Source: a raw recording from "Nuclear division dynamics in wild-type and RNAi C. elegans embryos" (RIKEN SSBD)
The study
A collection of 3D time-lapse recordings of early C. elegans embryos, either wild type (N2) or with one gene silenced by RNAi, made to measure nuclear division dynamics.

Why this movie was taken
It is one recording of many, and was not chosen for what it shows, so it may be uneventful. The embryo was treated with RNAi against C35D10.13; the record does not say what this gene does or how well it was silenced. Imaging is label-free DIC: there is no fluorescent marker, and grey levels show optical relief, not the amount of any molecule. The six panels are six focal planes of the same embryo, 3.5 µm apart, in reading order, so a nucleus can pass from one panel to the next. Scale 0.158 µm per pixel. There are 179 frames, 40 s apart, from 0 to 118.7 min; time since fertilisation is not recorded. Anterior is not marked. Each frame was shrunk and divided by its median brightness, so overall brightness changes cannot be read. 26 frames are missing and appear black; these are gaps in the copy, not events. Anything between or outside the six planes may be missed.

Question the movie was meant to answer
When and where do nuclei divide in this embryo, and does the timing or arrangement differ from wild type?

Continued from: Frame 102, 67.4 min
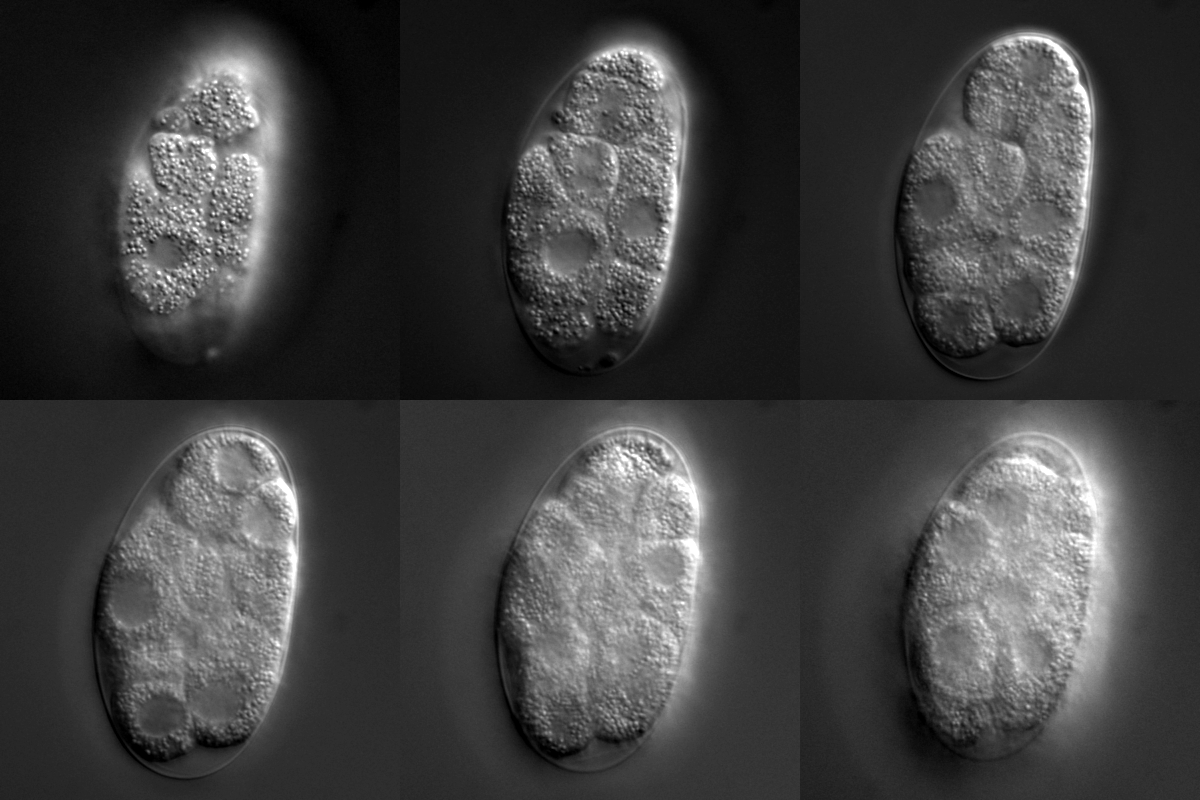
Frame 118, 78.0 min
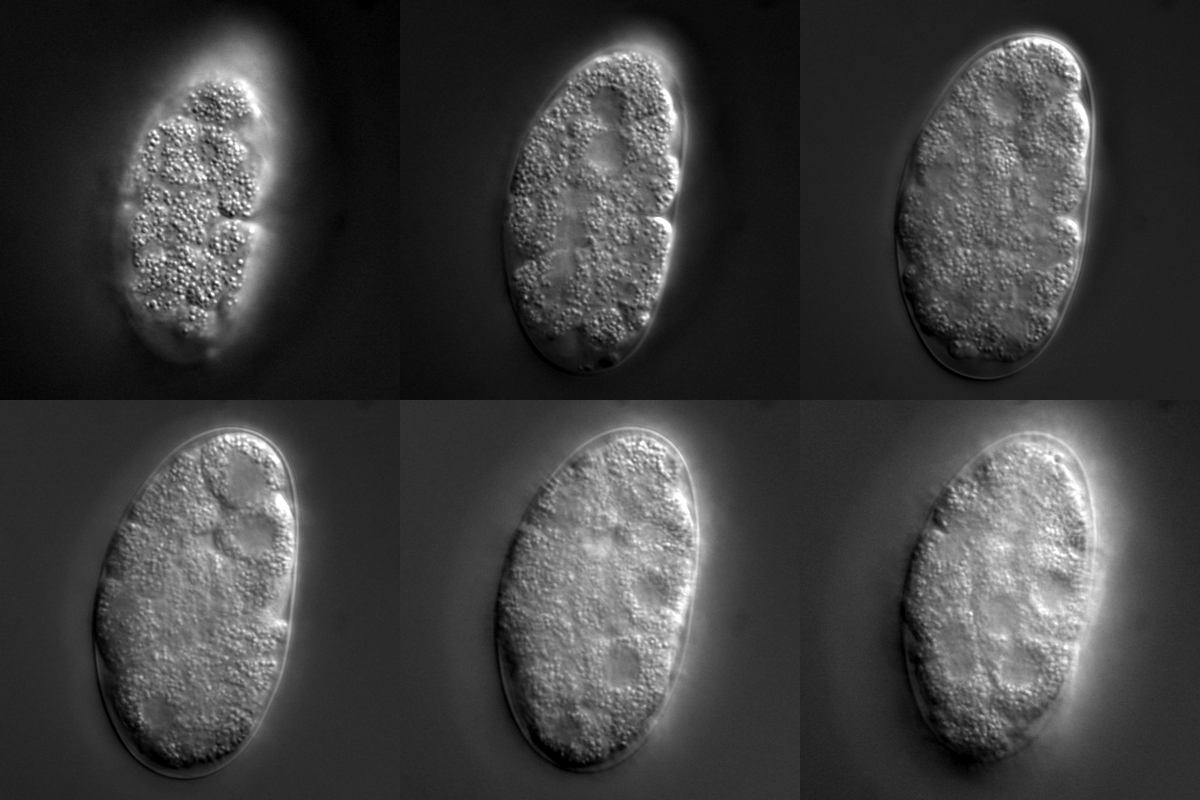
The AB cells pass through another nearly synchronous division, probably taking them from eight to sixteen cells and the embryo to about 23. Their large nuclei are mostly still smooth at 69.4 min, though the uppermost is already irregular in outline; most fade from about 70.0, with the anterior pair among the last. By 76.0 min smaller lobes and new borders replace the large anterior and upper cells, so anaphase and furrowing fell mainly between about 71 and 76 min. That is about 20–25 minutes after the previous AB furrows, longer than the earlier 17, as wild-type cycles also lengthen. Re-formed nuclei are mostly unresolved, so the count is inferred.

Two posterior nuclei by 69.4 min confirm C's division. Presumed MS and E daughters keep nuclei through the AB mitoses. So does P3, whose nucleus can be followed at the posterior pole through most of this interval and still persists 36 minutes after P2's furrow. That agrees with its place as the slowest lineage, and nothing here shows a delay.

The daughters fill the anterior and posterior-flank gaps, while a cleft sharpens on the opposite flank. One presumed E nucleus shifts slightly inward, but ingression is unproven.

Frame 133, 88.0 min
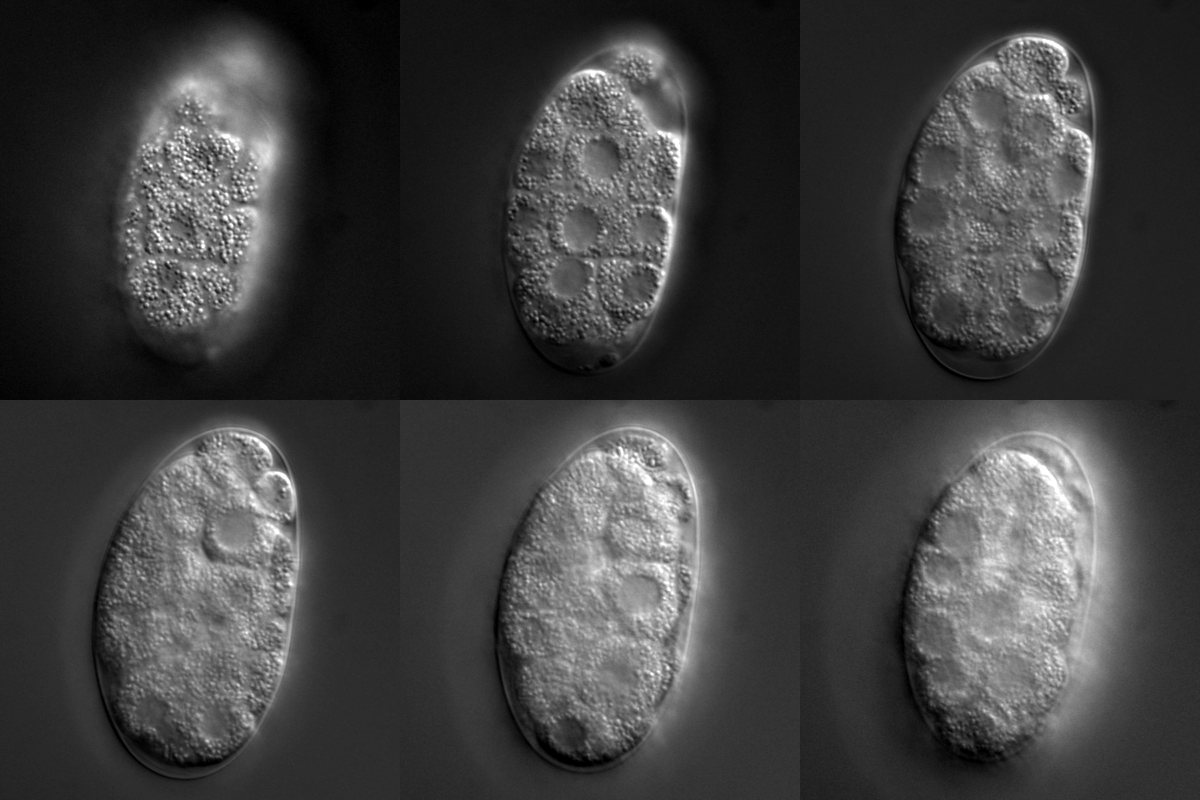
The AB descendants leave mitosis and rebuild their nuclei, supporting the inferred sixteen AB cells, while the germline lineage takes its turn to divide. In the upper planes, paired clear areas at 80.0 min sharpen into round nuclei, and by 82.7 min a straight boundary separates one such pair. By 88.0 min many cells there hold one smooth, enlarged nucleus, as expected in interphase.

At the posterior pole, the nucleus followed as P3's softens at about 80–81 min. Its clear zone lengthens across the cell at 82.0–83.3, and by 84.7 a cleft has cut off a small rounded cell on the flank from an apparently larger one at the pole. These are plausibly D and P4, about 43 minutes after P2's furrow. P3 has the longest cycle seen so far, but without a matched control that length cannot be called slow.

Posterior cells sink from the upper planes after 82.7 min, opening a gap under the shell. A neighbouring cell with a large nucleus, possibly an E daughter, shifts slightly inward as cells lie outside it. This strengthens the case for early ingression, probably through apical actomyosin constriction, without proving it. Some deep nuclei on the same flank blur, perhaps MS descendants entering mitosis.

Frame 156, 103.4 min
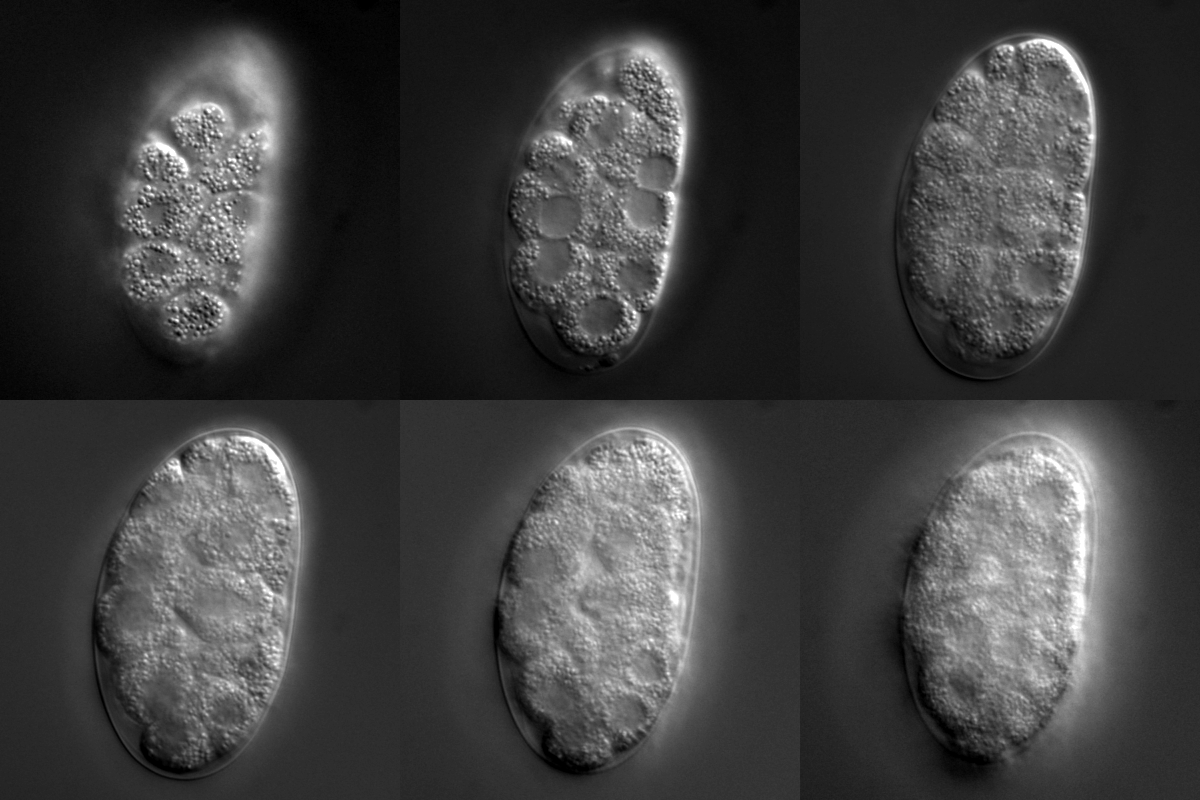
Gastrulation now seems to be under way, strengthening the suggestion of early ingression. The two presumed E daughters, recognised by their large nuclei, lie in the embryo's interior in the middle-to-deep planes by 96–100 min, with yolky neighbours between them and the shell; the flank cleft and posterior gap have closed. In wild type, Ea and Ep internalise from about the 26-cell stage (PMC3583717), with apical actomyosin constriction drawing them inward as neighbours spread over them. Their nuclei persist through 100.7 min, then lose definition by 103.4, so mitosis may be starting.

The cells just anterior to them, presumably the MS daughters, divide earlier. Their deep nuclei dissolve by 90–91 min and a cleft cuts off a rounded lobe by 91.4, about 30 minutes after MS divided. The E daughters therefore outlast their cousins, as in wild type, where their cycle is nearly twice as long (PMC7972452). On the opposite flank another cell clears at 96.0 min and then breaks into smaller areas; its lineage is unresolved.

From about 97 min the embryo turns again. Several surface nuclei on the E flank and anterior end rise a plane and slide across the upper face. Large round nuclei still fill many of these cells at 103.4 min as they bulge into lobes against the shell, so most of the next AB round has yet to begin, about 28 minutes after the last furrows.

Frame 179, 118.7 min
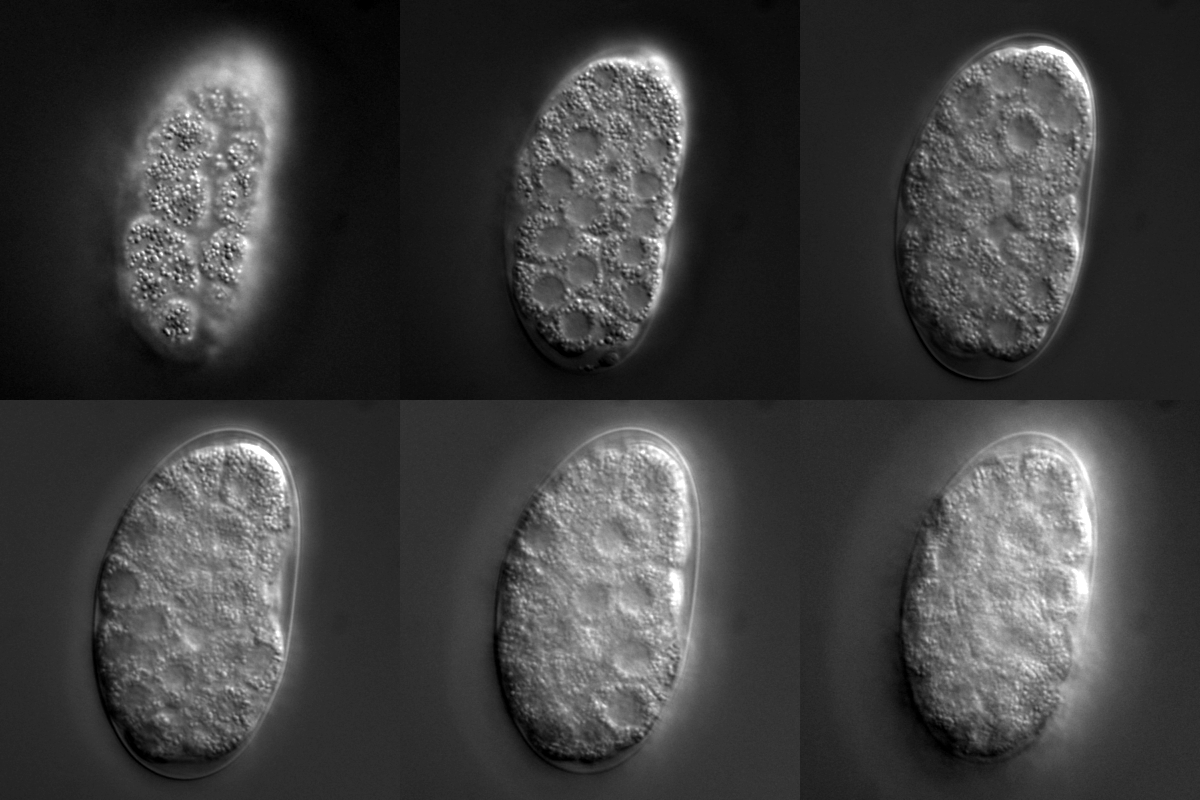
The surface cells pass through a staggered round of division, taking the presumed AB lineage from sixteen toward 32 cells and the embryo to perhaps 45–50. Several cells just beneath the upper surface keep large clear nuclei until about 103–106 min, one anterior cell has become two by about 107–108, and others still hold large clear zones near 110. Mitosis is therefore spread over several minutes and follows the previous AB furrows by 30 minutes or more, continuing the lengthening of cycles. Smaller, more numerous nuclei appear from 108.7 min, and by 118.7 about a dozen fill that layer. Division without growth probably shrinks both cells and nuclei. The embryo's outline smooths as surface lobes flatten and posterior spaces narrow, probably through renewed adhesion after mitotic rounding, while a cleft separates two lengthwise rows of cells in the upper plane after about 113 min.

The large internal E-like nuclei disappear. The clear zone of one broadens across the embryo at 103.4–104.0 min and is lost by 104.7, and smaller deep nuclei are present by the end. This is compatible with E division after ingression, as in wild type (PMC7972452), but four E cells cannot be confirmed. At the end of the recording, early divisions and internalisation look broadly wild-type-like, without matched late controls or secure tracking of every lineage.

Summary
The zygote turns one large cell into many small ones without growth, using polarity to make lineages differ in size, division axis and timing. The pronuclei meet at 0.0 min, centre by 2.0, and the first furrow at 6.7 yields larger AB and smaller P1. AB divides at about 19–20 min and P1 at 21–23, building the four-cell rhomboid. AB daughters enter anaphase at about 33 min and skew chirally, EMS furrows at 37–38 and P2 at 41–42. Further AB rounds fall near 50–51 and 71–76 min, then staggered after about 104. MS and E divide at about 59–61 min, C at 64–67, and the cell followed as P3 at 82–85; the presumed MS daughters divide near 90–91. Presumed E daughters lie inside by 96–100 min, suggesting gastrulation. Known mechanisms, namely PAR polarity, P2 signalling and cortical actomyosin, would explain these patterns, but DIC shows only their outcomes. By 118.7 min, many small surface nuclei show that divisions have continued.

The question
The movie answers this partly. Division times and places are clear up to about eight cells: the unequal first division (5.3–9.3 min), the AB–P1 lag (17.3–23.3), AB, EMS, then P2 (31–42), and the four-cell arrangement at 27.3. The AB round at 50–51.3, MS and E at 59–61 and C at 64–67.4 are readable with less certain identities. After about 70 min, crowding, rolling and missing frames prevent full tracking. Two wild-type embryos of the same collection, sampled about every 2 min from the four-cell stage through P2's division, show the same order, the same AB handedness and similar spacing, with P2 dividing roughly 6–8 minutes after the AB pair in all three. Later timing has no matched comparison: P3 divides about 43 minutes after P2, but its wild-type counterpart could not be timed securely, so no delay is shown. One embryo and an unverified knockdown leave small effects, or a role for C35D10.13, open.

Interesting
1. The embryo's cells circulate about its long axis and then turn back. At about 39–46 min upper cells move ventrally as dorsal cells rise, while the polar body stays put; at 48–51 min, as the AB cells divide, C moves back dorsally by about 7 µm and MS the opposite way below. At least the first roll also occurs in wild type, so it is not an RNAi effect. Contractile rings or chiral cortical flow in a compressed embryo could drive it; other work shows that ring forces can turn the two-cell embryo inside its shell (PMC11194556). I am fairly sure of the motion, not the cause. Nuclear tracking with labelled histone in uncompressed embryos, with and without RhoA or formin depletion, would test it.

2. The presumed E daughters outlast their MS cousins. Born at about the same time near 60 min, the MS daughters divide near 90–91 min, while the large E nuclei persist to about 101–104, after they have moved inside. In wild type this lengthening accompanies ingression (PMC7972452). Confidence is moderate because identities rest on position. Lineaging with an E reporter and a cell-cycle sensor, in treated and control embryos at matched temperature, would test whether it is preserved.

3. Interphase nuclei become smaller as cells divide: compare 27.3 with 118.7 min. Smaller cells probably supply less nuclear import material and membrane. I am confident of the trend, not the mechanism. Measuring nuclear and cell volumes in 3D, and altering import or embryo size, would test it.

